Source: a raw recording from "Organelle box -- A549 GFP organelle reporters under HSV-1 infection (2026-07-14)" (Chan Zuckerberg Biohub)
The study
Live A549 human lung adenocarcinoma cells, each well carrying one GFP-tagged organelle marker, were left uninfected or infected with mCherry-tagged herpes simplex virus 1 (HSV-1) at MOI 3 and imaged by spinning-disk confocal every 3 h.

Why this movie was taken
It is one of 32 infected fields for this marker (wells C3, D3); 18 uninfected fields (A3, B3) are the controls. It was not chosen for what it shows. Top left: GFP, archived as ATG101 (autophagosome formation sites); the name is doubtful, as the pattern matches EDC4 (P-bodies) on other plates and lines may have been swapped. Top right: label-free phase. Bottom left: viral mCherry, which fills infected cells. Bottom right: Hoechst (DNA). GFP is a maximum projection that may not span the cells' whole depth; the others are single planes. Six frames, at 0, 3, 6, 9, 12 and 15 h after virus was added; 0.351 µm per pixel. Fluorescence has fixed contrast with gamma 0.7, and bright parts can saturate. Bleaching, drift and focus are uncorrected; cells can move, divide or detach unseen between frames.

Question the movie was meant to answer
Do the GFP pattern, cell shape, viral mCherry and DNA stain change over 15 h after virus is added, and if so when and in which cells?

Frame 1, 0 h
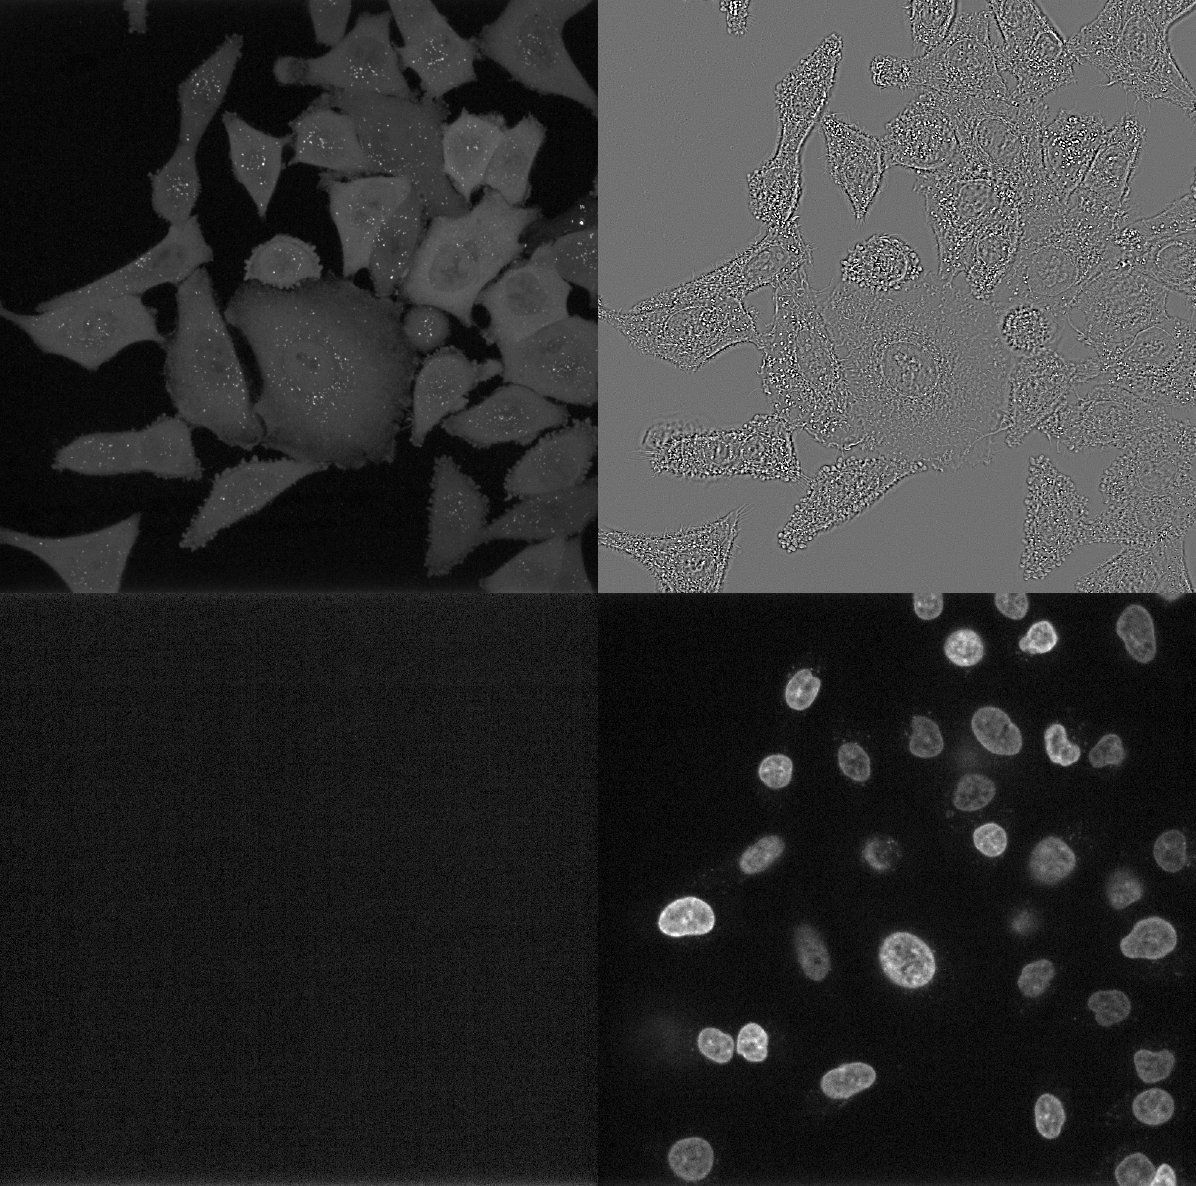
These A549 cells are lung carcinoma epithelial cells that, before infection takes hold, run their own transcription and translation and stay spread on the substrate through actin and adhesions. The GFP protein divides between a diffuse pool and many small foci per cell. If it is ATG101, part of the ULK1 complex, the foci would be sites where autophagosomes start; if it is EDC4, they would be P-bodies, where mRNA is decapped and stored. Many discrete dots in unstressed cells fit P-bodies at least as well, but the pattern alone cannot settle it.

HSV-1 is known to deliver its capsid to the nuclear pore, express genes in waves, replicate DNA in nuclear compartments that displace host chromatin, degrade host mRNA through vhs and counter autophagy through ICP34.5. The experiment asks when such takeover alters the foci, shape and DNA.

At 0 h no cell shows mCherry above noise, so viral reporter expression has not begun, though bound virions would be invisible. Most cells are spread, and their nuclei are interphase, with textured chromatin and dark nucleoli. One very broad cell with a large nucleus is probably polyploid. A few cells are already rounded, too early to blame on viral gene expression.

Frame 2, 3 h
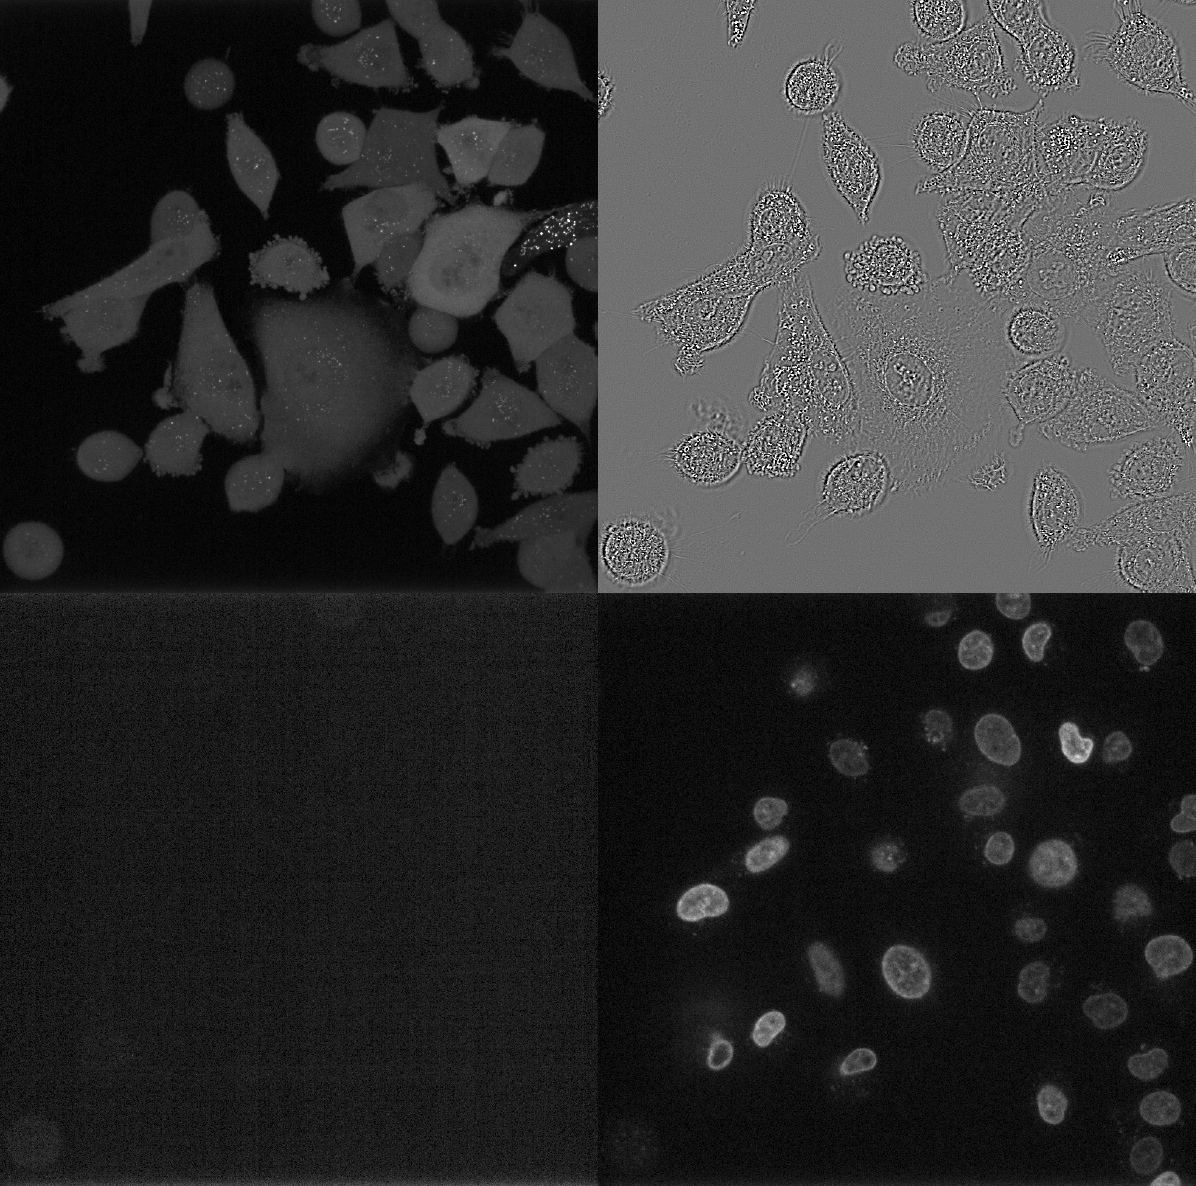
The infected cells are starting to lose their grip on the substrate, while viral expression is only just emerging. Many formerly spread cells have rounded or drawn in, and fine retraction fibres show that their edges pulled back from surviving adhesions. The paired lower-left cells have contracted until they meet only at a narrow point. Cells cover about a fifth less area than at 0 h, whereas cells in three uninfected fields spread slightly over the same interval. Infection, or something in the inoculum, is therefore a better explanation than handling alone. HSV-1 is known to remodel actin and adhesions.

Faint mCherry now fills the rounded cell in the lower-left corner and one at the top edge, probably early reporter expression, and a trace outlines the left member of the lower-left pair. Most rounded cells remain at noise, so shape change is visible before reporter in them.

That left member has DNA in a rim around a dark centre, consistent with chromatin displaced by viral replication compartments. Reporter and rim in one cell suit an early-infected cell, though one plane cannot prove it. Other nuclei mostly keep their texture but look dimmer, as they also do without virus.

Foci are fewer or fainter in many cells, but bright in one at the right edge. Uninfected cells lose foci over these 3 h too, so this early loss cannot be credited to the virus.

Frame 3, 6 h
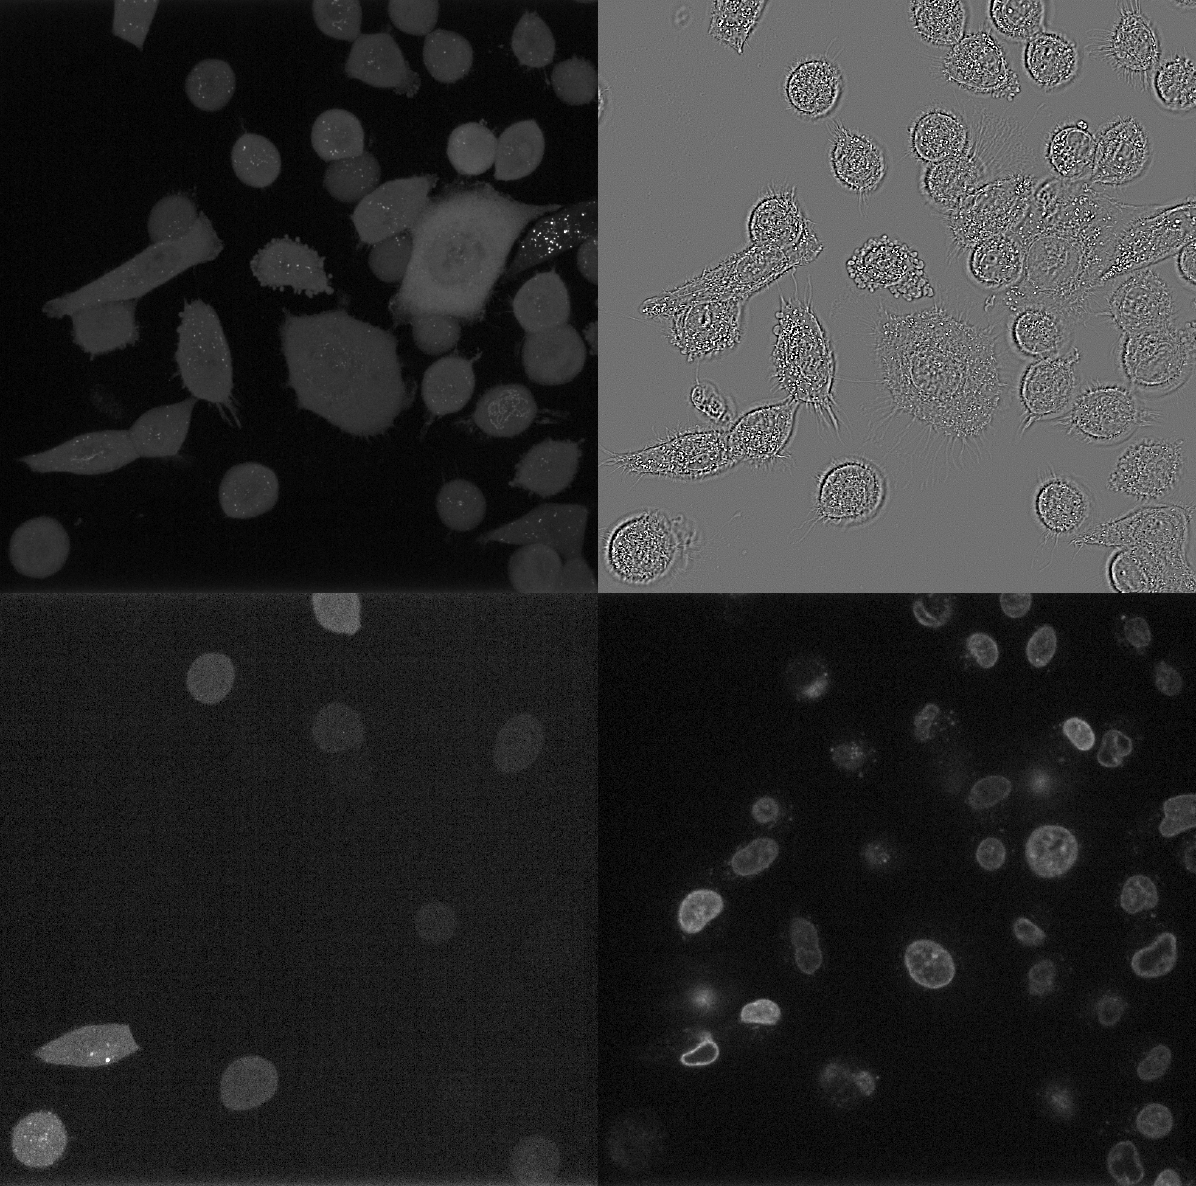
Viral gene expression has now clearly begun, but cells are out of step: nine carry clear mCherry and a few more sit barely above noise. It is brightest in the lower-left corner cell, the elongated lower-left cell and one at the top edge. In other work the onset of an HSV-1 reporter differed by more than 3 h between cells infected together at MOI 5 (PMC5671993), so this spread is expected. The elongated cell is the one with rimmed DNA at 3 h; its rim is now sharper, and bright mCherry puncta have formed in it, perhaps viral assembly sites or aggregates. Several other mCherry-positive cells also have hollowed or marginal chromatin, strengthening, though not proving, the replication-compartment reading.

Rounding has spread, and the giant cell has contracted, leaving retraction fibres, yet it and many rounded cells show no clear mCherry. Uninfected cells keep spreading over the same hours, so the rounding goes with exposure to virus even where the reporter is not yet detectable. Rounding is not one-way: the elongated cell has re-spread and broadened its contact with its neighbour.

GFP foci persist in several positive cells, so reporter onset does not simply dissolve them. One mCherry-negative cell at right has gained a GFP meshwork around or over its nucleus, and the elongated cell shows streaks; the marker is probably moving onto another structure, of unknown identity.

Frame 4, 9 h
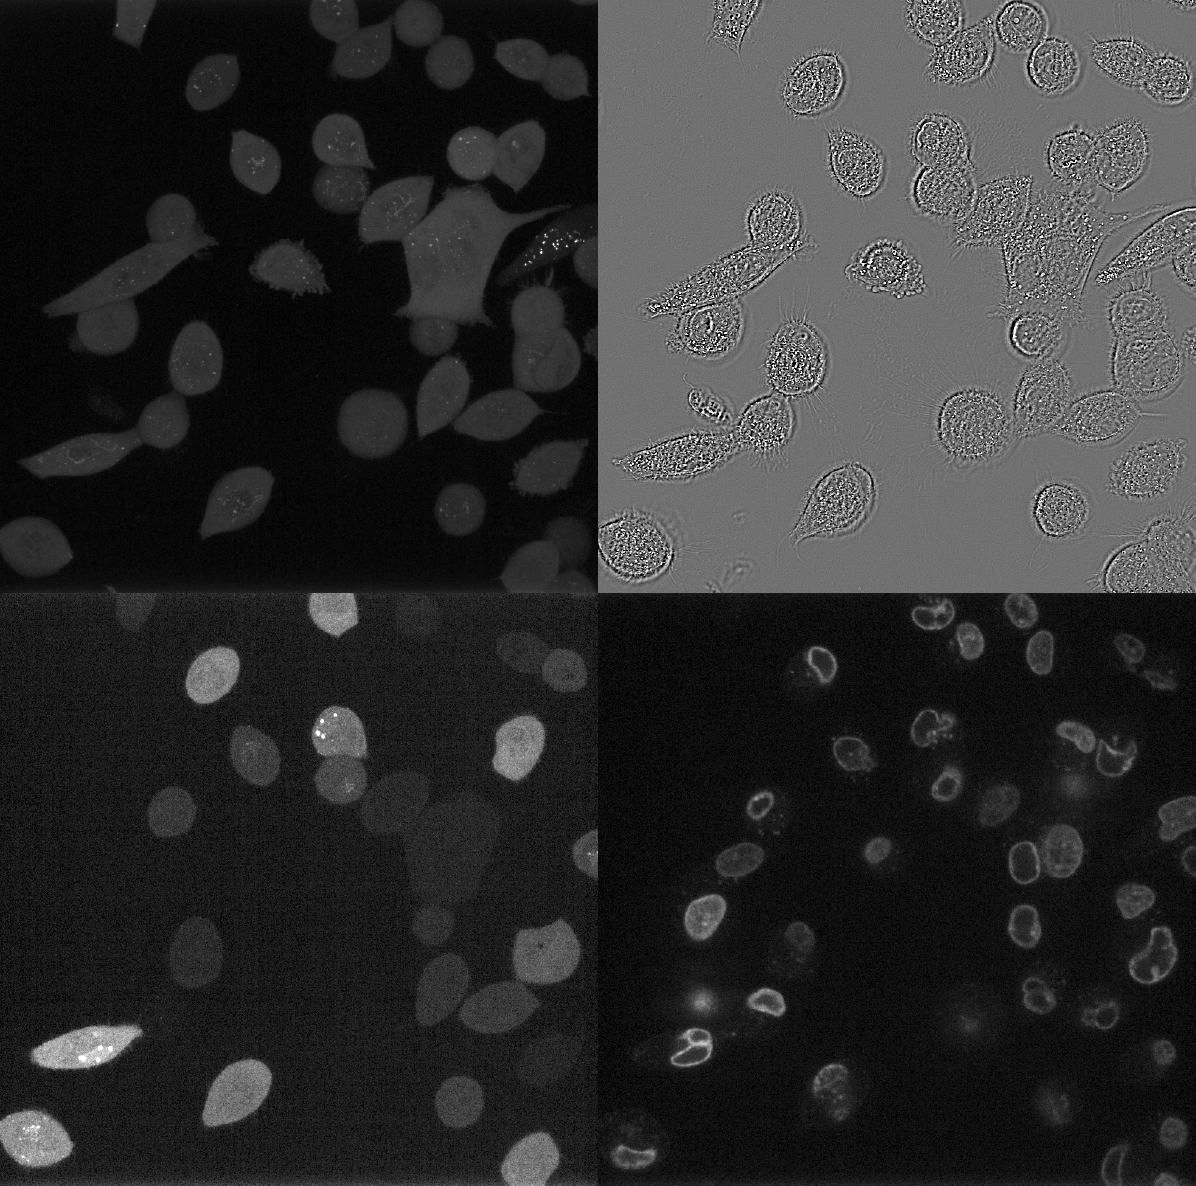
Viral gene expression has spread to most cells and deepened in those that began first: about 25 now carry mCherry, and the 6 h positives are much brighter. The broad cell at right that stayed spread is faintly positive, while the giant cell has rounded without clear mCherry, so expression and rounding remain poorly coupled. Several cells have relaxed from spheres into spindles, some bright with mCherry, so rounding is not yet terminal detachment.

The broad cell has probably fused with a neighbour. The small rounded cell tucked against it at 6 h is no longer outlined in GFP or phase, and its nucleus, now rimmed, lies beside the broad cell's own textured nucleus inside one continuous, evenly labelled cytoplasm. HSV-1 glycoproteins can fuse cells, but without a membrane label the small cell could instead have slipped underneath. GFP foci are also plainer in the joined cell.

More nuclei show DNA rims, and the elongated cell's rim now encloses two dark compartments, as expected if viral replication compartments are growing and pressing chromatin outward. mCherry puncta mark several positive cells, including the elongated one and an upper central cell, and could be viral assembly sites or aggregates.

GFP foci have become curved streaks in several positive cells, whereas an mCherry-negative cell at the right edge keeps bright discrete dots. This suggests infection reorganizes the marker. The cell with the 6 h meshwork is now mCherry-positive and the mesh has gone, so that pattern was transient or left focus.

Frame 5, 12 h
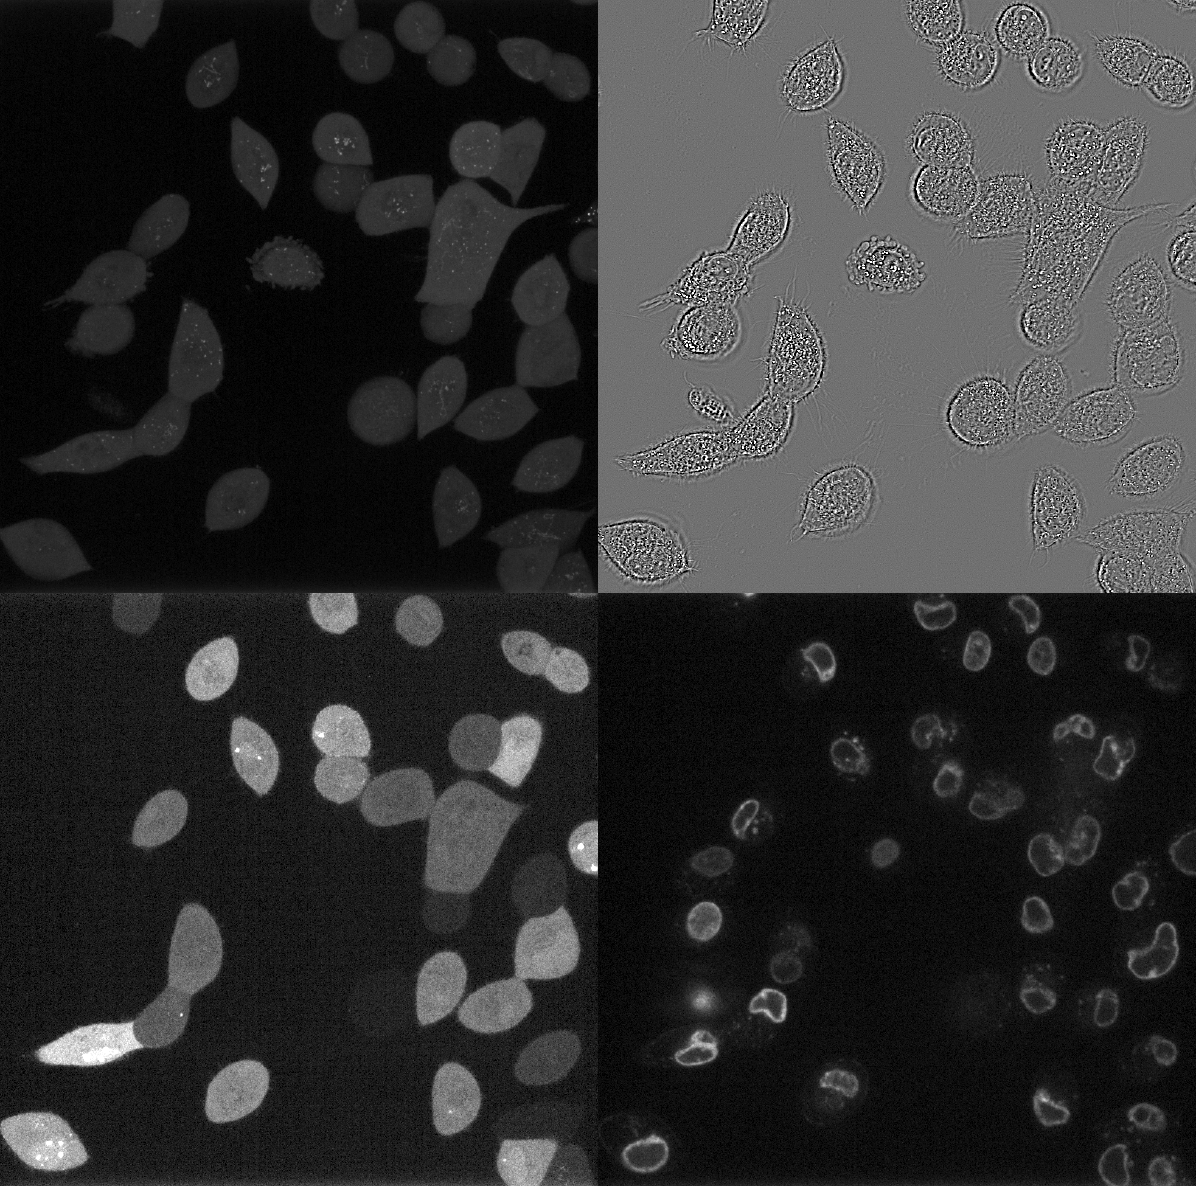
Viral gene expression has now reached most of the population: about 30 cells carry mCherry, and the late starters are catching up while early ones brighten. The broad cell went from barely positive to clearly positive as it drew in its lower margin, and its two nuclei remain side by side in one evenly labelled cytoplasm, as a fused cell would. The giant rounded cell is only just above noise; its faint signal partly reflects a single plane, and its DNA is out of focus.

Shape still does not follow expression. Several positive cells re-spread into spindles, while the long mCherry-negative cell at left contracted and the negative central cell kept the blebbed outline it had at 0 h and a small, compact nucleus. Infection too early to detect may explain the left cell, and prior damage the central one.

More nuclei are rimmed, indented or lobed, including the broad cell's own nucleus and that of the newly positive cell beside the elongated one, consistent with growing replication compartments.

The GFP marker passes through its streaked state at different times in different cells. Streaks have given way to dots or clusters in the elongated cell and in the cell beside the broad one. They have newly formed or lengthened in the upper-left spindle, the cell next to the giant one, a faintly positive spread cell at lower right and a rounded, still negative cell near the top. Streaks therefore look like a stage each cell crosses on its own schedule, though focus may contribute. The dot-bearing negative cell has mostly left the field, removing that comparison.

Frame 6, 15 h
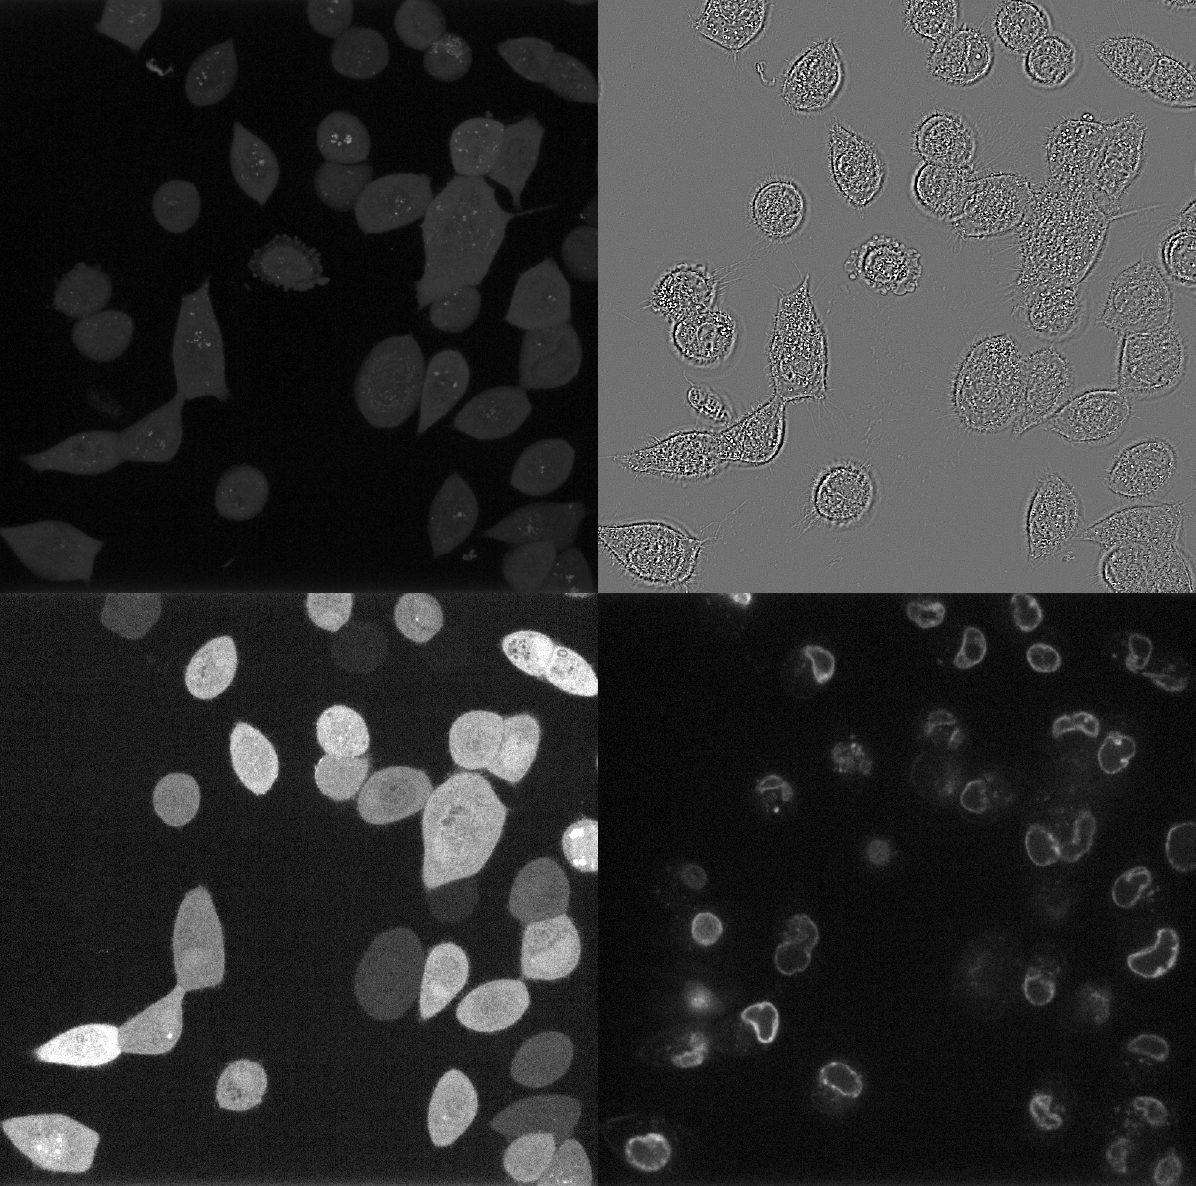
Viral gene expression is still climbing in the late starters: the broad cell and its rounded upper neighbour brighten sharply, and the giant cell, barely detectable at 12 h, is now faintly but clearly mCherry-positive as it re-spreads. Two rounded cells near the top edge also emerge, one faint and one barely above noise. The central blebbed cell and the left pair remain at noise.

The giant cell has gained a fine GFP meshwork, and the barely positive cell near the top carries a dense one, as another cell did at 6 h before turning positive. Three cells have now shown the mesh just as mCherry emerges, so it probably marks a brief early stage of infection. In two other infected fields a mesh-bearing cell was likewise negative or faint for mCherry and lost the mesh 3 h later. Later-stage cells hold fewer, larger clusters, clearest in the upper central cell.

The bright upper-right pair and the newly rounded lower cell contain mCherry-excluding holes, probably vacuoles or swollen organelles. mCherry puncta have gone from the upper-left spindle but enlarged at the right edge, so puncta do not simply accumulate.

DNA rims persist in many nuclei, but are patchy in the spindle and elongated cell, from further chromatin disruption or a changed focal plane. Positive cells still retain mCherry, so widespread lysis is not evident.

